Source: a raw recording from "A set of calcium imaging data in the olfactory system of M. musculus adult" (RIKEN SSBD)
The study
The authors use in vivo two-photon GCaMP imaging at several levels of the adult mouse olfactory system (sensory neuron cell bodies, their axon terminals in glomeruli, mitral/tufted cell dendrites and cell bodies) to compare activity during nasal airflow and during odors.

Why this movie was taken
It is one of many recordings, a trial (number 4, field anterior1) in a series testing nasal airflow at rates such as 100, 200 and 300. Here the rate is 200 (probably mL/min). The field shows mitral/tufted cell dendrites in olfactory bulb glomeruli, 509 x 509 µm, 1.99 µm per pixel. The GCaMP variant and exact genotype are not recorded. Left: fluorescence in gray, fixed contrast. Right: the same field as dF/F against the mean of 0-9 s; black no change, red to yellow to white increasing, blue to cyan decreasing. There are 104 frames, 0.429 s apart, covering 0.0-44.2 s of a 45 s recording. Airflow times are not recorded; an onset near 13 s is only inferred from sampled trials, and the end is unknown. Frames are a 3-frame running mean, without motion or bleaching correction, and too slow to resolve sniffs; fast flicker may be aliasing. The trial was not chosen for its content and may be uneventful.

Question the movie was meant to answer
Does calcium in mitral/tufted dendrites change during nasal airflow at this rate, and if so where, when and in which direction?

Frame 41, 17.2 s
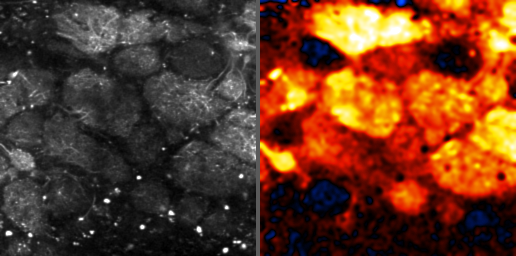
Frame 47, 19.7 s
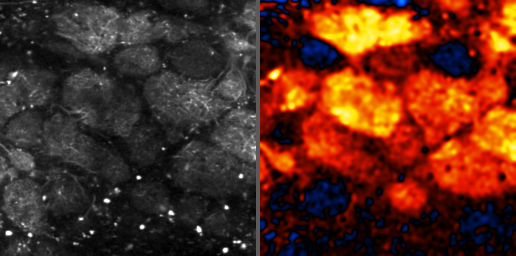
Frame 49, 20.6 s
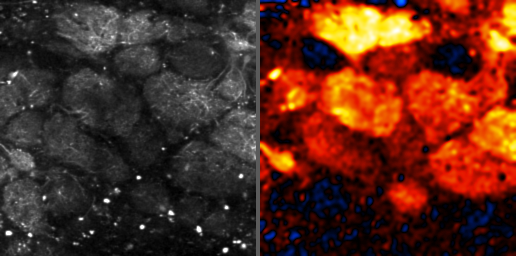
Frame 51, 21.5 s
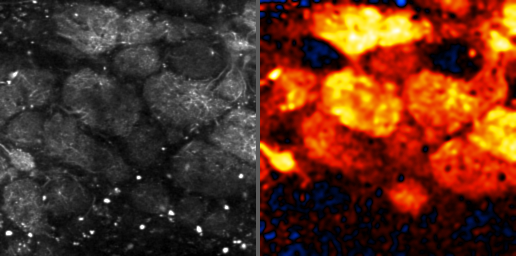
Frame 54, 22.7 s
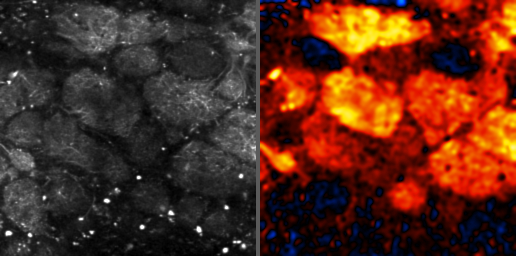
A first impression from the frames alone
Sign inversion: weakly suppressed during excitation, raised from its end. Seen: this tuft is a few percent low at 15.0-19.7 s, crosses its mean at 24.0 s, is clearly raised by 24.9-26.2 s and then waxes and wanes until about 34 s. A neighbouring territory joins it only briefly near 33.5-33.9 s. Removing out-of-focus light from excited neighbours would lower it, not raise it, so the inversion is hard to explain optically. Inference: post-inhibitory rebound or an input with opposite preference. It is separate from the striped glomerulus, which was not clearly suppressed.

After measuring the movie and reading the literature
Glomerulus quiet in strong airflow, active after
In all five recordings with stronger nasal airflow, one small relay station in a mouse's smell centre stayed at or slightly below its resting level while its neighbours were active and brightened for about ten seconds afterwards; in the one weak-air recording opened it brightened during the air, so the later rise does not need prior silencing, but the cause is untested.

The cause could not be tested: there is no view of sensory input, no manipulation and no airflow or breathing record, and only one trial each at rates 100 and 300 was opened.

What is seen is firm. In 5 of 5 trials at rates 200 and 300, one dim tuft near the lower right corner stays at or slightly below its floor while most of the field is excited, then brightens within a frame of the excitation's collapse and stays raised for about ten seconds. The later rise is present in 6 of 6 movies. Flow-free windows of the same movies never reach these values (a check against). Of 838 positions scanned, only this tuft was low then raised. Motion and stray light do not explain the rise, and a 3-frame mean cannot produce it.

The dip is weaker than the first reader implied. The tuft is already low before flow begins; against that moment it falls about 2% on average and not at all in the main trial. Baseline choice could make most of it at rate 200.

In the one trial at 100 the tuft rises during flow and is raised further after. A late rise therefore does not require earlier suppression, which weakens post-inhibitory rebound without excluding it: including the 300 trial, deeper dips do go with larger rises. My first alternative, a steady drive masked by inhibition that tracks the large neighbour, also met contrary evidence. The tuft does not mirror that neighbour during flow in the five stronger trials, and at 100 it rises while the neighbour is still more excited than it is at 200 when the tuft is silent. A slower, thresholded or different mask remains possible, about as likely as a change in the sensory input itself, which published glutamate imaging favours.

Two other territories also step up as the field collapses, in at least 5 of 6 movies, so the late rise is not unique to this tuft. The claim that a neighbour joins only near 33.5 s is wrong; it is raised earlier.

The nearest paper I opened, PMC11908152, reports that nearly half of mitral/tufted glomeruli increase then decrease with odour strength. What is left as new is the airflow stimulus and the after-activity, in one glomerulus of one mouse. The source paper was not found and may plot it. I score this a new case of a known kind.

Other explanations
1. Rate-dependent or off-type sensory input (about 37%): the input itself is reduced by strong flow and increased after it, through ambient odour washed out and returning, recovery of desensitised sensory neurons, or breathing change. For: PMC8059884; a check shows no link to the big neighbour; two other territories (L at the left edge, G at lower left) also step up at the collapse in at least 5 of 6 movies. Against: a pure off input should not rise during flow in 100_2. Cannot be separated from the best explanation without input imaging.

2. Post-inhibitory rebound, the first reader's reading (about 12%). For: low then high in 5 of 5; largest dip and largest rise both in 300_2 (r=-0.73 over five). Against: 100_2 gives +19% late with no prior suppression, although part of that is already present during flow (step at the collapse only +16% to +22%, a check, against +18-30% rises from below baseline at 200); r=-0.07 within the four 200 trials, too few to exclude a link; 10 s is long for membrane rebound (inference).

3. Artefact. Rise: about 3%. Dip at 200: about 25% that it is mostly baseline choice. Out-of-focus light from neighbours would act in the opposite direction; the local ring gives only +1 to +8% post-flow, and subtracting it leaves +15 to +23% at 200.

4. Coincident spontaneous wave (under 3%): timing within one frame in 5 of 5.

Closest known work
Nearest: PMC11908152 (opened, passages): M/T glomeruli in awake mice that increase then decrease with odour concentration ('ID', 362 glomeruli, nearly half), lateral inhibition needed in their model; greater excitation goes with greater suppression in other glomeruli. Same: sign depends on stimulus strength. Different: odour, not airflow; no relevant hit for rebound or offset. Left as new: airflow as the stimulus, and activity after the end.

PMC8059884 (opened, passages): M/T suppression mirrored in glutamate input; slow returns after offset. Odour; bears against local inhibition.
PMC3578271 (opened, passages): OFF and inhibited juxtaglomerular cells at odour offset. Cell bodies, odour.
PMC3027679 (opened, passages): deodorised nasal flow in rat; 33 of 45 M/T cells insensitive, 12 changed. Same kind of stimulus; no suppression-then-rise in the passages read.
PMC6397952 (opened, passages): M/T cells selective for concentration increases or decreases; spikes, odour.
PMC8691435 (abstract opening only): clean-air glomerular patterns in honey bee.

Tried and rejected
Masking proportional to the big neighbour: rejected, no frame-by-frame mirror in the five 200/300 trials and no shared threshold. Motion: rejected. Surround light: rejected for the rise. Chance place: 838-position scan found only T. Chance time: 120 flow-free windows do not reach the flow or post values. Baseline choice: not rejected for the shallow dip at 200. Suppression predicts rebound: no link within rate 200 (r=-0.07, n=4); r=-0.73 with 300_2 included. Shared wave with L, S, G, N: correlations inconsistent across trials, though T-G is zero or positive in all six (+0.01 to +0.54). Uniqueness of the step up at flow end: rejected, L and G share it.

